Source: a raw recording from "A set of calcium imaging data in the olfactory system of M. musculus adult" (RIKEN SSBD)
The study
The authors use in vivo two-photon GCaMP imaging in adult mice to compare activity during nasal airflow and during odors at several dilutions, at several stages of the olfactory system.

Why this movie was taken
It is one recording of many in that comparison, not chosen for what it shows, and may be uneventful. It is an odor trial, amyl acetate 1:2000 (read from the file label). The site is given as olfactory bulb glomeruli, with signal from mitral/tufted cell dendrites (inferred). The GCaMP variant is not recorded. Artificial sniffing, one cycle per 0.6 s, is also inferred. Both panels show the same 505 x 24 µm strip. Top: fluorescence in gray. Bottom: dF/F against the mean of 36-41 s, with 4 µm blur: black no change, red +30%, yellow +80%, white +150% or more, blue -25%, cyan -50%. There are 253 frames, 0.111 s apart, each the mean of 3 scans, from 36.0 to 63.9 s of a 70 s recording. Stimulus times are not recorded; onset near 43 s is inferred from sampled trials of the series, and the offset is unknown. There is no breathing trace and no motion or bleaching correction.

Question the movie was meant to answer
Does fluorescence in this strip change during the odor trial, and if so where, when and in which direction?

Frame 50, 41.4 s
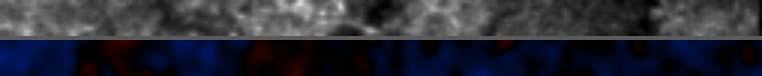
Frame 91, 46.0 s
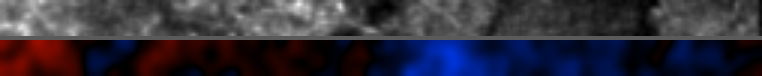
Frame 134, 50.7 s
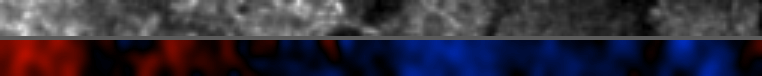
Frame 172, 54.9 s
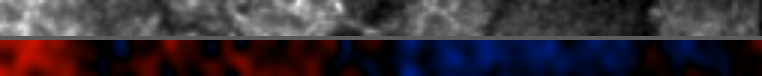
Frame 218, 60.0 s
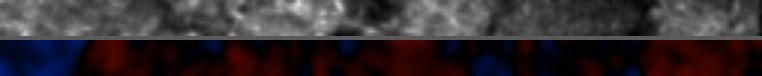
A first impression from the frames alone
Suppression in one channel does not scale with the large burst in the excited channel. Seen: the glomerulus across the gap misses its upswing in the same sniff as the near-end burst (43.2-43.6 s). At 44.0 s, with the near-end tufts still near +80%, it is no more suppressed than at 48.0 s or 50.3 s, when those tufts are near or below baseline. Within later cycles it is least suppressed when the near-end tufts peak. The excitation collapses within about a second, while the suppression holds for about 11 s. Inference: the near-end tufts are unlikely to be the direct source of this suppression. Odor antagonism or inhibition of the channel's own receptors, or interneurons driven by glomeruli outside the strip, fit better. Slow or saturated lateral inhibition remains possible.

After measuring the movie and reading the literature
Odor quiets one glomerulus without matching neighbor's burst
In one trial, while a banana-like odor was on, one relay station in a mouse's smell center dimmed for about 12 seconds and lost over half of its airflow rhythm, and it dimmed no more during a distant neighbor's large brief burst than after it, although the recording cannot say what caused the dimming.

What is missing comes first. There is one odor trial, with no other dilution, no measure of sensory input, no silencing and no airflow trace. The cause of the suppression is untested, and claims below cover this one glomerulus in this one trial.

The first reader's observation holds. In the sniff in which the near-end glomerulus starts its burst, the glomerulus across the gap fails to rise (43.3 s). Its decrease is 14% during the burst and 15% afterwards, although the near end falls from +65% to +6%. All 324 of its decoded pixels fall. Two details change. The decrease lasts about 12 s, and the near end stays slightly raised and more rhythmic until the odor ends. One argument drops out: the two glomeruli peak together within each sniff, but they did so before the odor.

The inference is weaker than it looks. Up to the end of the odor, a slow function of the near-end signal fits the suppression as well as a simple odor step (R2 0.963 each). Only the edges separate them. The slow function under-predicts the first sniff and cannot explain recovery within a second. A fast saturating function remains close (0.907 against 0.947). Recovery also starts about 0.6 s before the near end falls, but this is one event and is not clear in the other two suppressed regions. In the companion airflow trial, strong near-end activity comes with excitation here, yet airflow drives this glomerulus directly and could hide inhibition.

Other measurements also count against a neat story. The signal was already 2-3 SD low just before the burst, and the far region is suppressed slowly, over several sniffs. One detrended correlation, over a window that includes the burst's decline, has the sign expected of lateral inhibition.

The suppressed glomerulus loses over half of its sniff rhythm, while a middle region keeps its own. The regions that fall are those that airflow excites (rho -0.85, 22 neighbouring bins), which fits lost airflow drive but also any inhibition of active glomeruli.

I put 0.67 on the near end not being the main source. Receptor inhibition, inhibition from outside the strip and reduced airflow cannot be separated. Motion, bleaching and frame averaging are unlikely to have produced the decrease.

The nearest work opened is PMC8059884, where suppressed calcium usually accompanies reduced glutamate input. What remains new is a timing comparison in one trial. The probable source paper was not available.

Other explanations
Probabilities sum to 1.
(1) Inhibition from active glomeruli outside the strip, 0.28. For: could affect B, C and D. Against: nothing direct; untested.
(2) Inhibition of B's own receptors or sensory neurons by amyl acetate, 0.27. For: fast loss of rhythm with little phase change in B (-137 to -138 and -132 degrees); rebound after odor. Against: no input imaging; C and D fall too, and D falls slowly, so one mechanism for all three is doubtful. 'Antagonism' is loose, since one odor was given.
(3) Fast saturating inhibition from A, 0.22. For: A stays slightly active throughout; R2 0.907 to 56.5 s; onset within one frame. Against: step fits better; predicts a first sniff deeper than seen (-0.149 against -0.112); B recovers about 0.6 s before A falls, 1 event; airflow trial.
(4) Slow inhibition built up by A's burst, 0.08. For: equals the step before offset (R2 0.963), and B does ease from about -0.16 to -0.13. Against: under-predicts the first sniff; cannot give recovery within about 1 s.
(5) Reduced nasal airflow during odor, 0.12. For: the airflow-excited regions B, C and D fall together. Against: A's rhythm rises, though A is odor-driven; no flow trace.
(6) Artefact of motion, bleaching, display or averaging, 0.03. Mean shifts are 0.4 µm or less; B recovers above baseline; sign is opposite in the airflow trial; all 324 B pixels agree. Averaging of 3 scans limits onset order to about 0.11 s and cannot create a 12 s decrease. The excerpt starts at 36 s, so slower earlier drift is unseen.

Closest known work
Nearest opened: PMC8059884 (passages read). Mouse glomeruli with glutamate and mitral/tufted calcium: suppressive calcium responses nearly always come with reduced glutamate, with little evidence for lateral inhibition; receptor inhibition is named as a possible cause. It also allows interglomerular inhibition in a small fraction of glomeruli. Same: odor suppression in tufts and the question of its source. What is left as new: only the moment-by-moment comparison with one bursting neighbour and the loss of sniff rhythm, in 1 trial.
PMC8578712 (passages): tuft suppression persists under GABA-B block and disappears under APV+NBQX. Authors read this as largely not presynaptic inhibition; no neighbour comparison.
PMC6367436 (passages): strong lateral inhibition comes from about 5% of glomeruli on average, while weak inhibition is more common.
PMC7335155 (passages): antagonism in sensory neurons, with mixtures.
PMC13116878 (passages): basal glomerular activity depends partly on nasal airflow.
PMC6597857 (passages): suppression under artificial inhalation.
PMC3027679 (passages): airflow and bulb rhythm in rats.
PMC10904487 (passages): review, nothing on this point.
Not in the open collection: PMC6474342, PMC7443284, PMC4633092. Inagaki 2020 seen only as a citation.

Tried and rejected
First colour decode was wrong above about +30%; corrected from the palette. A-B cycle correlation depends on window: +0.82 at 46-54 s, +0.53 detrended (p 0.053), but -0.69 (p 0.002) detrended when two to three cycles of A's decline are included. The last has the sign lateral inhibition predicts; B does deepen in the one to two sniffs after the burst, but the value rests on a few cycles, so neither sign is relied on. A first model fit used data only to 55.6 s and favoured no model strongly; the end point was then varied. The model comparison is in-sample, with autocorrelated data and no error bars, and the step was given its start and end times from the data, which favours it. The airflow plateau in a check and the odor plateau differ in drive to B, so B-on-A slopes there (+0.59) do not test inhibition. Checks were cut short and rerun in a check. N rises after stimulus end in both trials; not pursued.

